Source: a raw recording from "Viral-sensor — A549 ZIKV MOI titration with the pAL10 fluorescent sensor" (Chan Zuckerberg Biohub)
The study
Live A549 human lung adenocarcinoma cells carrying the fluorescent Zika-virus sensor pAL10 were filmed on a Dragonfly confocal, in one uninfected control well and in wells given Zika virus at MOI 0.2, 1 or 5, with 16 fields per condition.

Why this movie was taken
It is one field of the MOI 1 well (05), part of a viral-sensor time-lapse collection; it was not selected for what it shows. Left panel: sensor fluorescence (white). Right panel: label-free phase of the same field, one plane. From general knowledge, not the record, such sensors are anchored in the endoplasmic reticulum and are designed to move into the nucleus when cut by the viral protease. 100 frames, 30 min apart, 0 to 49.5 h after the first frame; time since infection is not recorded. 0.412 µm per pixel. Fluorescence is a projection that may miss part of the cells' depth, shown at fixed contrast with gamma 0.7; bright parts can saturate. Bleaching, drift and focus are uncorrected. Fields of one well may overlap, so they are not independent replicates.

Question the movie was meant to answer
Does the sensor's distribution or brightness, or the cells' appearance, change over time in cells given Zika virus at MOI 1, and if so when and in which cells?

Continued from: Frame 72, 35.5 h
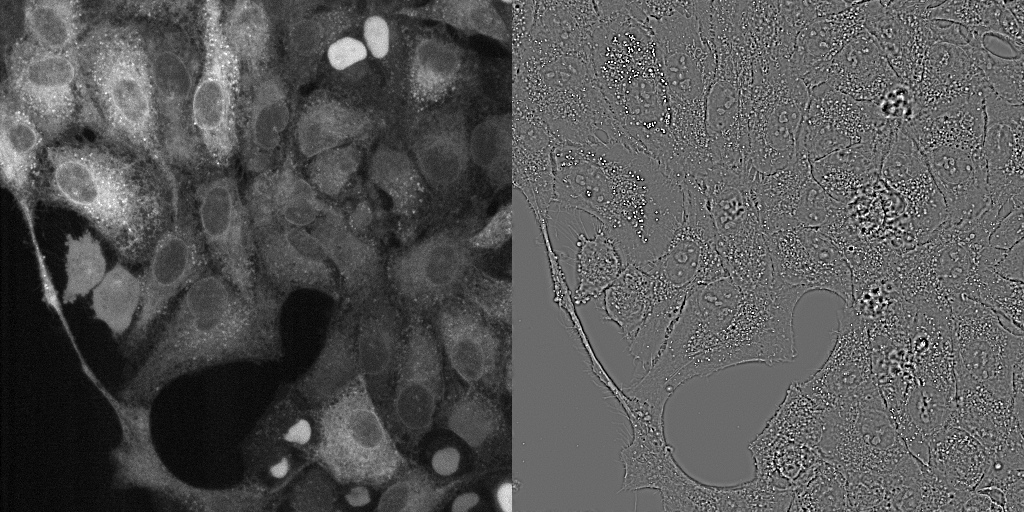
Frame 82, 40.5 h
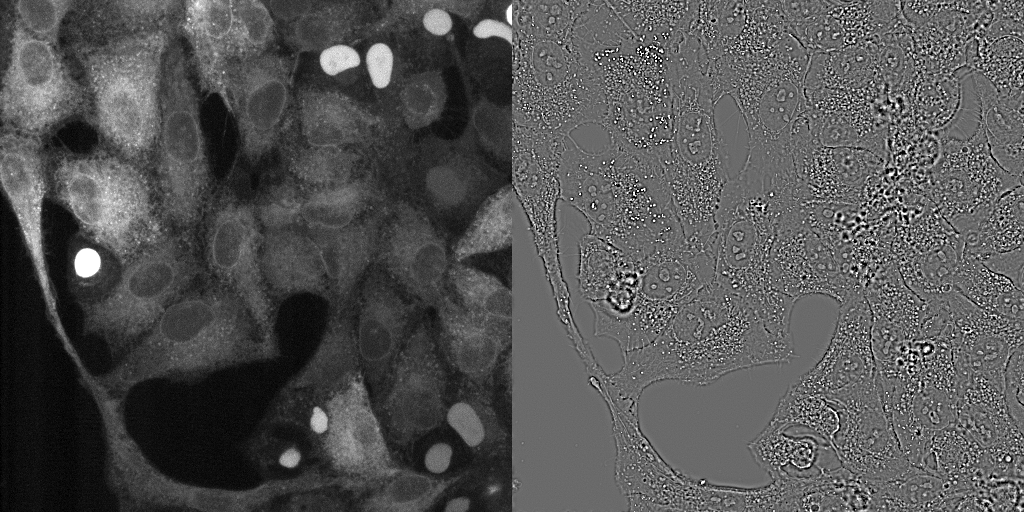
The infected spindle cell's daughters rebuild import-competent nuclei and then meet different fates. By 36 h released sensor has begun leaving their cytoplasm and saturates both nuclei, confirming that the bubbling pair at 35.5 h was dividing. The daughter with the lobed nucleus collapses into blebs around a bright remnant at 38.5 h, and its signal is gone by 39.5 h, which fits apoptosis-like death with leakage. Its sister rounds its nucleus and stays attached, again showing that a shared mother does not synchronise death.

Two more cells die. A saturated nucleus at the lower-right corner fragments at 40 h beside coarse refractile debris and is almost gone by 40.5 h. In the crowded centre, the cell that adjoined the one lost at 35.5 h breaks into rounded bodies at 38.5 h and leaves refractile debris. Its nucleus was still rimmed and did not outshine its cytoplasm, so this death came without clear release; bystander damage or infection too early for the sensor could explain it.

Release also advances on the right. One nucleus near the lower edge brightens steadily from 37 h, and a dimmer one in the upper sheet outshines its cytoplasm by 39.5–40.5 h. A puncta-ringed nucleus above it fills by 39 h but loses that fill at 40 h as the cell draws in. Nearby debris belongs to the dead central cell, so envelope breakdown before mitosis is as likely as death. The converted lower-island pair persists, though its lower cell develops ring-like refractile bodies, probably vacuoles or blebs.

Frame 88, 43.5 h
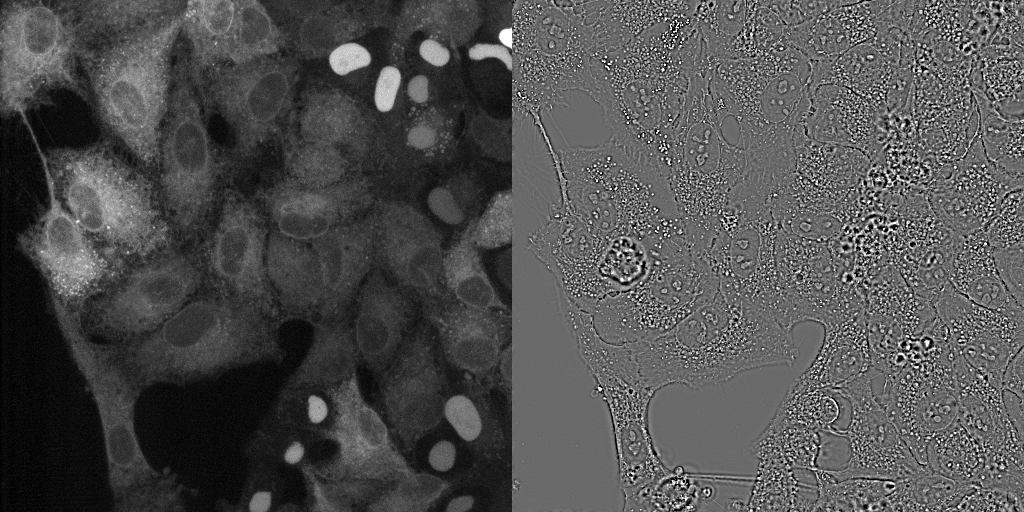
The spindle cell's last infected daughter dies. Its nucleus stays saturated through 41.5 h, then at 42 h only a bright fragment remains while the body shrinks onto retraction fibres as refractile blebs. Loss within one frame again fits apoptosis-like collapse and leakage of released sensor. It outlived its sister by about 3.5 h.

The neighbouring unconverted cell then fills the space. Its nucleus and puncta move down the process, and it broadens beside the debris by 43.5 h, leaving a thin tether behind.

At upper right, the puncta-ringed cell that lost its nuclear fill at 40 h rounds smoothly at 41 h and splits into two bodies by 41.5 h. By 42.5 h both daughters have filled nuclei with outside puncta, so the lost fill was envelope breakdown in a dividing converted cell, and import resumed within about an hour of separation.

At the free edge, the broad unconverted cell loses its lower right attachment and narrows, leaving taut strands beside a bubbling body of unclear fate. Other converted nuclei persist.

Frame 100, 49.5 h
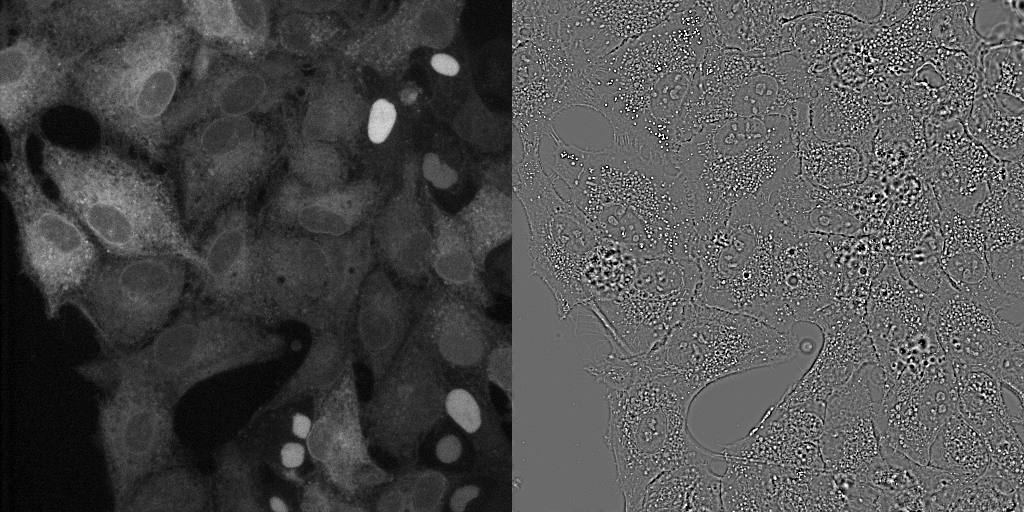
Infected cells are now dying in the upper right, where strong sensor release was concentrated. The two daughters born at about 41.5 h die in turn. One nucleus shrinks by 45.5 h and its signal is gone by 46.5 h. The other shrinks by 47.5 h, spreads into a dim angular patch at 48.5 h, probably as sensor leaks out, and leaves a ragged remnant. The large saturated nucleus beside them fragments at 47.5 h and has vanished by 49.5 h. At the right edge, large smooth bodies, possibly vacuoles or swollen blebs, surround a cell with a crescent nucleus by 45.5 h. That nucleus nearly disappears at 46.5 h, is bright again at 47 h and is lost at 47.5 h, so the cell may be tilting out of the projected depth or leaving the field, and its death is uncertain.

Death is still not synchronised: other saturated nuclei and the lower-island pair persist. Release has not stopped either, because another nucleus near the lower right loses its rim and becomes level with its perinuclear cytoplasm by 49–49.5 h. Most neighbours keep rimmed, darker nuclei, so release has not swept the sheet.

Unconverted cells close in at the free edge. The narrow cell respreads, shrinking the enclosed gap, while the bubbling body gives way to flattened cytoplasm by 47.5 h, favouring respreading over death.

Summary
The sensor begins on the ER and nuclear envelope, leaving nuclei dark. In infected cells, viral protease probably cuts it, and the released part accumulates in the nucleus as cytoplasmic signal fades. For the first 10 h, the A549 cells spread, migrated and joined without convincing release. The first nucleus, in a dim lower-edge cell, clearly outshone its cytoplasm at 11 h; the lobed nucleus, the spindle cell and several lower-island cells followed by 16.5 h, and others through 40 h.

Released sensor did not block mitosis. Three converted cells divided in full view, at about 19–20, 34–35.5 and 41–41.5 h, and two lower-edge cells partly out of view between 20.5 and 23.5 h. Their nuclear signal dispersed, probably as the envelope broke down, then refilled the daughter nuclei seen. Another cell divided at 14–14.5 h, and both daughters filled by 15 h.

From 24.5 h, converted cells died one by one: nuclear signal was lost, often within one frame, and phase usually showed refractile blebs, suggesting apoptosis-like death with leakage. One cell died at 38.5 h without clear release. Most neighbours kept rimmed, darker nuclei, divided and refilled gaps. At 49.5 h, several converted cells still survived.

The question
Yes, for a minority of cells. Sensor distribution clearly changes: all nuclei are dark at 0 h, saturated or filled nuclei stand in dimmed cytoplasm at 19 h, and more are present at 32 and 49.5 h. These cells' appearance also changes, from spread to blebbing debris, as beside the former lobed nucleus at 26 h. In two uninfected fields sampled over the same times, I saw neither a filled nucleus in cleared cytoplasm nor clusters of blebbing debris.

Whole-field brightness is uninformative, because expression varies and bleaching is uncorrected. Cells also become more crowded and somewhat more granular in phase in the uninfected fields, and puncta are as dense there, so neither marks infection.

The movie cannot prove that release means infection in each cell, that dark nuclei mean no infection, or that virus caused the deaths. Those claims need viral staining, a death marker and known infection time.

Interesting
First, division did not fix a cell's fate. The 14.5, 35 and 41.5 h sister pairs all died, roughly 3.5–16 h after division with sisters 2–4 h apart, but the pair born at 20 h both survived to 49.5 h, and several undivided converted cells died. Time from release, virus load or stress tolerance may matter more. I am confident of these fates, not of the cause. Blocking mitosis and comparing survival from release onset would test this.

Second, release did not sweep outward from dying cells: neighbours beside debris often kept dark nuclei to 49.5 h. They may resist through interferon, be infected below detection, or not have had time. In other work, RIG-I-dependent signalling protected A549 cells from Zika-induced apoptosis [PMC7349056]. Confidence is moderate for the pattern, low for the reason. Viral RNA or envelope staining at the endpoint, with and without JAK inhibition, could separate these.

Third, puncta persisted outside converted nuclei while diffuse ER signal faded. They may be lysosomal sensor or membrane the protease cannot reach. Similar puncta in uninfected cells argue against a virus-made structure. LAMP1, ER and NS3 co-staining, plus a cleavage-resistant sensor, would help.

